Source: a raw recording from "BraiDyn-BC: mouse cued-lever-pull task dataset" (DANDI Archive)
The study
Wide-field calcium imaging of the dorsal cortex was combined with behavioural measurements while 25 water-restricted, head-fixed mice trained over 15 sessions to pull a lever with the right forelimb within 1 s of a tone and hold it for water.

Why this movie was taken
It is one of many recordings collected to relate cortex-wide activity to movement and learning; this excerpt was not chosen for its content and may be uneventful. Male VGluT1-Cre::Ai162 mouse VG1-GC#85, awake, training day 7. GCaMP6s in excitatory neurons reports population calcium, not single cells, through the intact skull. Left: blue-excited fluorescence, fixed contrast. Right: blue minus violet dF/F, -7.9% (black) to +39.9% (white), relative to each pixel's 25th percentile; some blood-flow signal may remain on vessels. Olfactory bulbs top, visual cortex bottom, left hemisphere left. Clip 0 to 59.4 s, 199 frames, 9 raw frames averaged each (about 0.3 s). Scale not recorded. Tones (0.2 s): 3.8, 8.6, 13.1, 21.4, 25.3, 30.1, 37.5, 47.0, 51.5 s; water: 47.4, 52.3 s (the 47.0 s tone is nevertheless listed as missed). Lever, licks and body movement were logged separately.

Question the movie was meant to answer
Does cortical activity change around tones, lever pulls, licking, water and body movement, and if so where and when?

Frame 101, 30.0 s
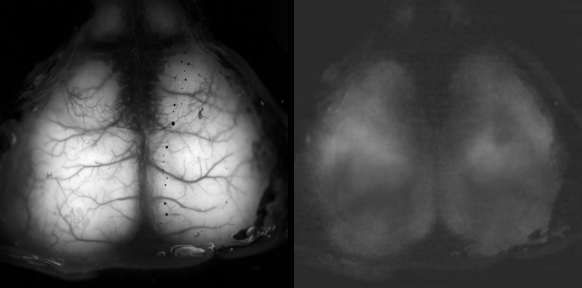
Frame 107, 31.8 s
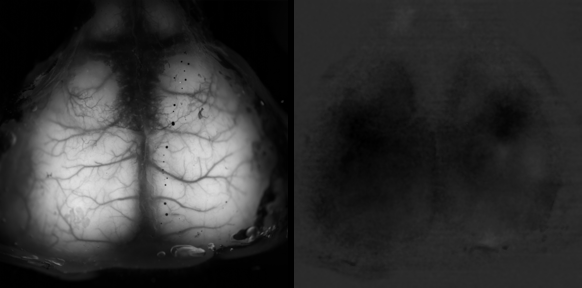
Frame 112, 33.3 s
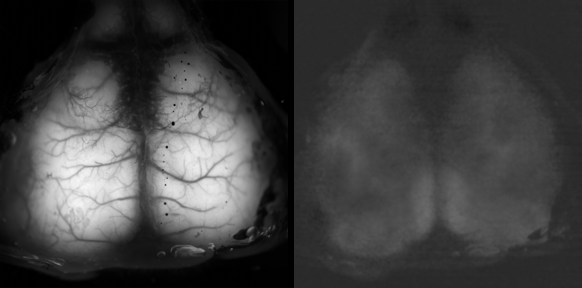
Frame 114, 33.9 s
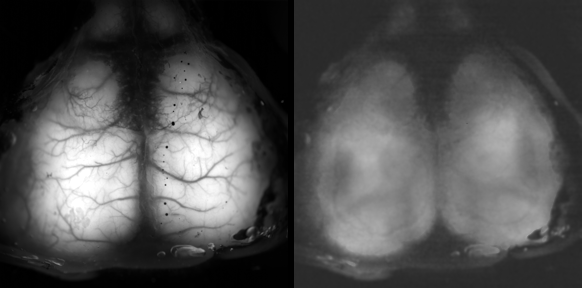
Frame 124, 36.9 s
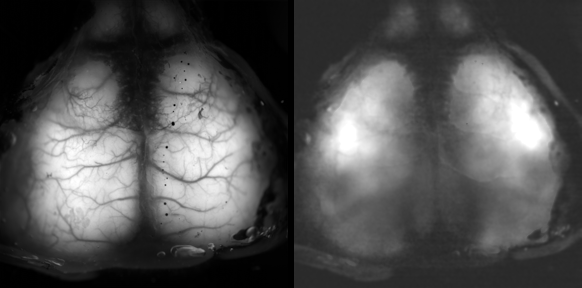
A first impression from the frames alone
Four spots, two frontal and two lateral, rise and fall together and oppose limb/trunk cortex. Seen: at 25.2 s the paired medial frontal and lateral spots are the only areas above reference while limb/trunk and visual cortex are very low. At 30.6-31.2 s the same kinds of spots drop first while neighbours stay active. From 54.3 to 59.4 s both pairs are low beside strongly or still active limb/trunk patches. The notes treat these separately, but together they suggest one network with both signs. Established: whisker somatosensory and whisker motor cortex are strongly connected. Inference: the network may follow whisking or whisker-directed attention and be suppressed when the mouse holds or moves its body. The lateral spots are also low at 0.0 and 39.0 s, when the frontal pair is less distinct, so coupling is not complete.

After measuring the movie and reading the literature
Whisker touch and whisker motor cortex fluctuate together
In awake mice, two frontal and two side patches of cortex, probably the whisker movement and whisker touch areas, brighten and dim together; they look dark during movement mainly because limb and trunk cortex becomes much brighter, not because they are shown to be switched off.

What could not be tested comes first: no whisker video, whisker-evoked map, atlas overlay or true violet channel was available, so the names of the areas and any role of whisking are inferred. The test of opposition that could be run, raw correlation, came out against it in 6 of 6 movies.

The four spots are real. At 25.2 s two frontal and two lateral patches sit at or just above reference while limb/trunk and visual cortex are near -8%. At 30.6-31.2 s the frontal pair falls first and the lateral pair follows. They appear in raw blue too. They move together beyond the shared brain-wide signal: 0.88 raw, 0.72 with the global signal removed, 0.65 with trunk, visual and anterolateral signals removed, and similarly without the discovery frames. Coupling exceeded the time-shift null in 6 of 6 movies from four mice. Separate hot spots appeared in 47 of 48 seed tests, though with a lenient radius. It is weak in mouse 124 and for the left lateral seed of mouse 63.

Opposition to limb cortex is mostly contrast. Frontal-trunk correlation is 0.01 to 0.78 before global-signal removal, which itself pushes correlations negative. In the main movie limb/trunk goes from 1.5% quiet to 20.7% moving, frontal from 3.1 to 5.5%, lateral from 2.3 to 8.3%. Two results lean the other way: all areas fall with movement in the resting movie, and the day-3 frontal mean dips from 3.0 to 1.7. Brief reversals occur in 0-26% of clear changes.

Could processing have made this? Averaging nine frames blurs time but cannot create paired distant spots. The 25th-percentile baseline sets what counts as above or below zero, so the signs at 25.2 s are relative, and visual cortex there is clipped. The excerpt is one minute per movie. The estimated violet signal shares the map, which is against the reading, but frontal-lateral coupling stays at 0.81-0.91 in 6 of 6 movies after removing it at several lags.

The best explanation is the whisker sensorimotor network, whose published positions fit the spacing. It is not isolated: frontal signals also follow anterolateral cortex closely. The coupling is well known: barrel neuron spikes map onto barrel and motor cortex of both hemispheres (PMC5328594), and M1-barrel correlations of 0.895 and about 0.70 are published (PMC5438099). The data paper does not report it in the passages read. This is a repeatable rediscovery; the open point is only whether brief whisker-limb trade-offs are a behavioural switch.

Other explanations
1) Global-signal removal makes the result: about 3% for coupling (raw, partial and single-frame evidence); about 75% likely to account for most of the apparent anticorrelation with limb cortex, because raw r is 0.01-0.78 for frontal-trunk and 0.18-0.85 for lateral-trunk in 6 of 6 movies.
2) Blood flow or subtraction: about 5%. Against it: spots in raw blue, blue-only coupling 0.38-0.84, coupling unchanged by lagged violet regression. For it: an approximate violet signal (blue minus right panel, not independent) shares the map, r 0.79-0.85 in 4 movies, 0.52 and 0.13 in the others, so the first reader's own violet refuter is formally met. In the main movie that signal is opposite in sign and lags by 0.6 s, as blood flow after activity would.
3) Active suppression during movement: about 10%. The rest movie fits (frontal 9.4 to -3.6, lateral 11.0 to -4.1) but trunk and visual fall too (13.3 to 3.1, 14.0 to 2.6); day-3 frontal falls slightly.
4) Orofacial or licking cortex contributes: about 15%; still seen in two movies with no licks (rest and day 3).
5) Brief true reciprocal switching, as at 24.6-25.2 s: real in these frames but 0-26% of clear changes across movies.

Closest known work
PMC5328594 (passages opened), nearest: spike-triggered GCaMP maps of a barrel neuron show signal in barrel and motor cortex of both hemispheres, the same four-spot map, with hindlimb as reference region; described as a consensus network also seen by seed-pixel analysis. Differs: spike-triggered, anaesthetised and awake, no lever task, no stated whisker-limb opposition in the passages read.
PMC5438099 (passages opened): spontaneous GCaMP6 M1-barrel r=0.895 without and about 0.70 with global-signal removal (0.88 and 0.72 here). Differs: one mouse, seeds adjusted to maximise correlation.
PMC10120783 (passages opened): locomotion activates S1 in steady walk; connectivity falls in most areas, with probable barrel nodes modestly up at start. Treadmill, not lever task.
PMC5798595 (passages opened): positions of wS1 and wM1/wM2 only.
PMC10731520 (passages opened): whisking or forelimb movement raises the global cortical signal.
PMC10860602, PMC8285666: abstracts only.
Left as new: at most brief whisker-limb trade-offs in a lever task, not established here.

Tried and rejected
Phase-correlation registration failed on a library argument; replaced by brute-force matching in the same mouse (r 0.97, 0.99). Anticorrelation after global-signal removal rejected as proof of opposition. Whisker-minus-limb difference falls with load (rho -0.67 to -0.87 in task movies; -0.26, not significant, at rest) but reflects the limb rise. A box-maximum search hit its own box edge in places, for example mouse 124 right frontal peak at (224,129), so it was replaced by a local-maximum test. All ten searches used; no paper found stating whisker-limb opposition in this form.

